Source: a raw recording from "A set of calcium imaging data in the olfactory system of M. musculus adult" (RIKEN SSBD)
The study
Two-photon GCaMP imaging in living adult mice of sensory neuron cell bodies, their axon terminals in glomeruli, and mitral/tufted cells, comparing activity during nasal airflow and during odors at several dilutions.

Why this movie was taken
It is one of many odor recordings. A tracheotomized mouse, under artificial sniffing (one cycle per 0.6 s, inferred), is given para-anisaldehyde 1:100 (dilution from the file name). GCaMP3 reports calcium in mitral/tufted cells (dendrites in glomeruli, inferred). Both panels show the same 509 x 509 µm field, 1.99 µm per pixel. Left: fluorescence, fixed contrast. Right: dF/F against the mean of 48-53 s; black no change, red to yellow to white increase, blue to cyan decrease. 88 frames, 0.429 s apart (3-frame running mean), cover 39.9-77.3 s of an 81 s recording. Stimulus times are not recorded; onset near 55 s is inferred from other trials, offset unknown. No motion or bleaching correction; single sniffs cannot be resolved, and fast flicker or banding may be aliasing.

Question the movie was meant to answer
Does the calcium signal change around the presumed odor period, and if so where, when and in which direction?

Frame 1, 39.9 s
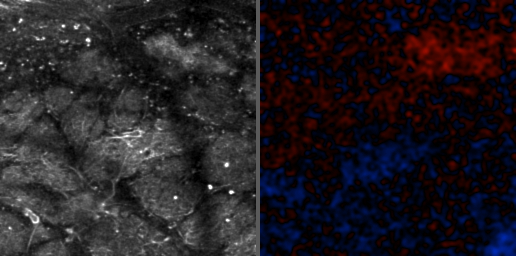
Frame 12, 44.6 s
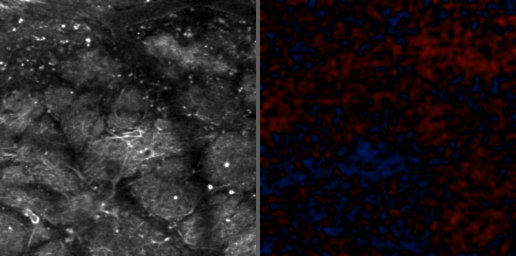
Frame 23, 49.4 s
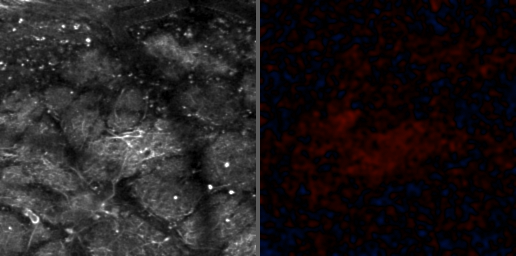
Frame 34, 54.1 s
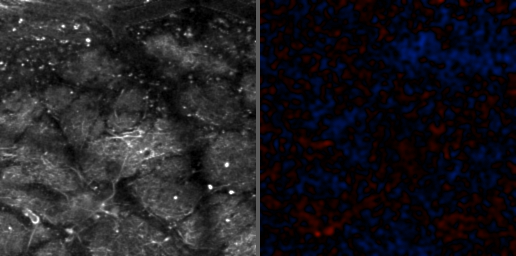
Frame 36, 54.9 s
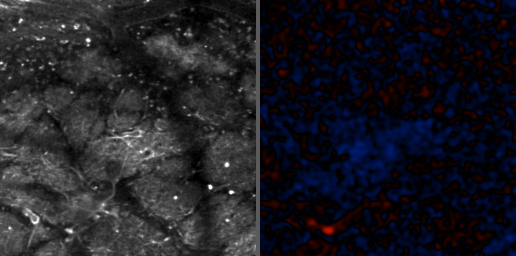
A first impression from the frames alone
The tissue that swings most before odor is the tissue suppressed by odor. Seen: before odor, the central neuropil (45.9 and 49.4 s) and the corner region (39.9, 40.8, 43.8, 45.1 s) show some of the clearest reversible swings. The band-like central dip at 45.9 s has nearly the same position and shape as the deep odor dip at 59.7-67.8 s. The notched glomerulus, the strongest odor responder, shows little pre-odor swing. The elongated glomerulus also swings and responds only weakly. Inference: suppressed areas may be those with the most airflow-driven ongoing input. Odor might remove that drive, or feedforward inhibition might act most visibly where there is calcium to lose. A map of resting sniff modulation could then predict the sign of the odor response.

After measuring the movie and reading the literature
Odor-suppressed areas pulsed with airflow beforehand
In one patch of one mouse's olfactory bulb, the two areas that an odor consistently darkened were among the four whose calcium pulsed most strongly with each puff of air beforehand, but the other two strongly pulsing areas were not consistently darkened.

What is untested comes first: without stopped airflow, other odors, other animals or sensory terminals, cause and generality stay open. The test of whether resting pulsing predicts suppression failed: only 2 of 4 strongly pulsing regions are consistently suppressed.

The first reader's sightings do hold. Before odor, the central, corner and elongated regions swing, and the notched glomerulus, a strong responder, hardly does. These swings follow the artificial sniff. Sampled every 0.429 s, a 0.6 s cycle should appear near 0.66 Hz, and it does in 3 of 3 trials. Because images are built line by line, the cycle should advance about 0.72 per frame height; the measured value is 0.73-0.77, coherence 0.93-0.95. This explains most of the banding, about two-thirds of the variance in these regions. Averaging weakens the rhythm but cannot create that gradient. In-plane movement is a poor account; axial movement is not excluded.

Corrected sniff amplitude is about 20% of resting fluorescence in the center, 25% in the corner and 2-4% in the notched glomerulus. Of 15 hand-drawn regions, the two suppressed in all three trials both pulse strongly; none of the 11 weakly pulsing regions is consistently suppressed, though one is in 1 of 3 trials. With so few regions Fisher p is 0.057. By pixel, suppressed tissue has median amplitude 0.22 against 0.07 elsewhere, rho -0.35, and the association survives brightness correction and a shift null (p about 0.01). Without the suppressed areas it weakens to -0.19, so two regions carry much of it.

Among strongly modulated pixels 39% are suppressed, 32% flat and 28% excited. The elongated region pulses as much as the center but is not consistently suppressed; the lower-right region is excited. The center's bright part first brightens, then darkens.

Odor reduces the rhythm in 6 of 6 suppressed region-trials, by about half in the center and two-thirds in the corner, with recovery afterward; it grows in notched and oval. The elongated region also loses some without consistent suppression, and abolition is not shown. I infer reduced sniff-driven activity; whether by inhibition within the bulb or lost sensory drive is unknown, and published work supports both.

The nearest paper I opened, PMC6597857, already reports that suppression shows only above sufficient ongoing activity, and PMC13116878 proposes a partly airflow-driven basal map permitting decreases. What remains is the field-wide comparison with a sniff map, in one animal, one field and one odor. The likely source, Iwata et al. 2017, could not be read.

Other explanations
1. Floor/visibility: inhibition may be widespread but can darken only tissue with ongoing calcium. For: amplitude <0.1 gives 1% suppressed; PMC6597857 reports that detecting suppression depends on baseline activity. Against: nothing measured here. About 50% that this alone accounts for the association.
2. Odor inhibits the sensory neurons feeding these glomeruli. For: reduced sniff amplitude; PMC8059884 finds glutamate falling with calcium. Against: PMC8578712 favors feedforward inhibition. About 30%, untestable here.
3. Brightness confound: central and corner are the brightest. For: F0 explains about 41% of the absolute amplitude map; F0 itself keeps partial rho -0.35. Against: at similar F0 elongated has 0.21-0.22 and notched 0.02-0.04; partial rho given F0 -0.41. About 10%.
4. Breathing movement. Against: gradients explain 0.2%, no sign flips, slow drift at most 0.35 px. Axial movement not excluded. About 5%.
5. Chance overlap. For: two regions hold 88% of the suppressed area, Fisher p=0.057, association weak without them. Against: shift null p about 0.01. About 35% that it would not generalize.

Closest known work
Nearest opened: PMC6597857 (passages read). Same: suppression of mitral cells is visible only when activity before odor is high; clean air patterns activity. Differs: single cells and fluctuation over time. Left as new: comparing a sniff-amplitude map with odor suppression across one mitral/tufted field, and the loss of the rhythm in two suppressed regions.
PMC8059884 (passages read). Same: suppressed calcium usually goes with reduced glutamate. Differs: no resting sniff map as predictor.
PMC8578712 (passages read). Same: suppression read as inhibition of ongoing firing; survives GABA-B block, lost with APV+NBQX. Differs: no sniff map.
PMC13116878 (passages read). Same: stable, partly airflow-driven basal map argued to allow decreases. Differs: ratiometric basal level; no such correlation in passages read.
PMC11908152 (passages read): suppression grows with excitation; no resting predictor in passages read.
PMC7378796 (passages read): sniff locking without odor separates tufted from mitral cells; not glomerular odor sign.
PMC3610170 (passages read): sniff-locked signal in clean air, also outside responding areas; no suppression map seen.
PMC7335155 (passages read): odor antagonism in sensory neurons; background for rival 2.
Kollo et al. 2014 and Economo et al. 2016 were seen only as citations, not opened.

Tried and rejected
Noise: background swing 0.007, no alias peak. In-plane movement: checks. Saturation: at most 0.6% of gray pixels in sampled frames. Brightness alone: partial correlation survives. The region correlation (-0.68) rests on hand-picked regions and weakens without the two suppressed ones. Sniff phase does not separate suppressed from excited regions. A parcel script failed and was rerun by another method.
Processing: the 3-frame mean attenuates the sniff alias about fivefold, so amplitudes are scaled up and depend on that correction; it cannot create a sniff-row phase gradient. Frame excerpting, smoothing, 8-bit gamma coding and unsubtracted offset can shift dF/F sizes, and neighboring glow may add to the center's early rise. They do not readily explain opposite signs in three trials. The rhythm in excited areas is measured on a decaying signal and is less certain. Puncta in responding tissue are not a clean movement control: they share its odor-period rise.

